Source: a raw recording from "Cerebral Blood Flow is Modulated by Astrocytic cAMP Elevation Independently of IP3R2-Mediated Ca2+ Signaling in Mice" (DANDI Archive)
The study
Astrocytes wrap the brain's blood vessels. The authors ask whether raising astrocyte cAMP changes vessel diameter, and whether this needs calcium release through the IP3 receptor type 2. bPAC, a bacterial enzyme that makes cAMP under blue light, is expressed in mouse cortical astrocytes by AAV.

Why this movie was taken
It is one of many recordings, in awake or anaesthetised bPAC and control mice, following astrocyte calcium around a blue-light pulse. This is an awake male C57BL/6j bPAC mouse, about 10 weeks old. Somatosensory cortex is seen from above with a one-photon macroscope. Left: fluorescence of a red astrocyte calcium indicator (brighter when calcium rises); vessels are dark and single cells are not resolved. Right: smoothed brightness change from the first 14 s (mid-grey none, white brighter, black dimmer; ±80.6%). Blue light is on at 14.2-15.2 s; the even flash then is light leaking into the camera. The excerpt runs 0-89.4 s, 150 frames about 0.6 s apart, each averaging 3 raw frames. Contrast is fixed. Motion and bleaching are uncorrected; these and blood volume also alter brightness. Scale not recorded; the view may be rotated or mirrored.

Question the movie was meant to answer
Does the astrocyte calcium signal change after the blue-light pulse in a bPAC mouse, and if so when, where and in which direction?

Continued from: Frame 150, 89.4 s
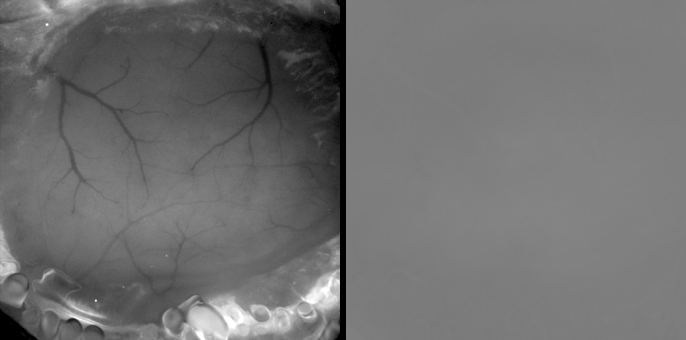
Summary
Astrocytes tile the cortex and wrap its vessels. Their calcium usually rises when Gq-coupled receptors open IP3R2 stores, whereas bPAC makes cAMP directly under blue light. Pooled calcium was steady to within about 3% until the pulse at 14.2-15.2 s. The 14.4 s flash was largely leaked light, but by 15.0 s the cortex exceeded it, and by 15.6 s, with the light off, astrocytes across nearly the whole window were strongly active. The signal peaked near 16.2 s at 80% or more, clipped centrally, and fell by 22.8 s to a plateau about 12% above baseline, probably through SERCA and plasma-membrane pumps. No front crossed the tissue, which suggests that many cells were triggered together. The head moved slightly from 13.8 to 16.2 s.

Weaker, window-wide rises followed, cresting near 28.8, 37-38, 60.6 and 70.2-70.8 s. The signal ended near baseline at 89.4 s. Lingering cAMP, store refilling or arousal-linked noradrenaline could drive these rises. Pial veins kept their width, but the paler vessel, probably an artery, looked about a tenth broader soon after the pulse and widened slightly again with the 37 and 70 s rises.

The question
Yes: the astrocyte calcium signal rises after the pulse. The increase is visible by 15.0 s, is clear of leaked light at 15.6 s, peaks near 16.2 s and has mostly gone by 22.8 s. It covers nearly all the exposed cortex, strongest centrally and around the paler vessel and weaker at the margins, while the cemented rim changes much less. A deficit of up to about 4% between 75 and 87 s is small enough for bleaching to explain.

Other recordings help with the cause. The same mouse, anaesthetised and given a 200 ms pulse, shows a smooth rise of about 43%, peaking near 18 s without head movement, so startle is not required and indicator brightening by the brief light is unlikely. Two other awake bPAC mice also rise. One awake control was already in a spontaneous rise at the pulse and fell afterwards, so it shows no added response but is a poor baseline. Startle may still enlarge the awake response, and IP3R2 is untested.

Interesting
1. Late rises recur irregularly, up to about 55 s after the pulse. The rises are certain, their cause is not. The awake control has rises above 20% of its own, the same mouse has none under anaesthesia, and the 70 s rise here begins with movement, so arousal is the simplest reading for that one. Those at 28.8 and 60.6 s show no movement. Record running and pupil size, and block noradrenergic receptors.

2. Astrocytes near the paler vessel respond more and keep their excess longer than those between the vein trees, and cortex beyond one vein tree crests up to a second late in the 37 and 70 s rises. Territories may differ in excitability or noradrenergic input, while uneven bPAC or indicator expression could explain the amplitudes. The pattern is fairly certain. Map expression and illumination, then image single cells and endfeet.

3. The paler vessel widens by roughly 7-13% at 18.6-19.8 s while the veins do not. In the same mouse under anaesthesia, an equal brightening brings no apparent widening, so glow alone does not produce it. Arousal, cAMP or endfoot calcium could dilate it. Confidence is moderate, since the change is close to the resolution limit. Extra blood may also help steepen the first decline, from about a third of the excess lost at 18.6-19.8 s to 40-50% at 19.8-21.0 s. Image arterioles at higher magnification and measure haemoglobin reflectance.

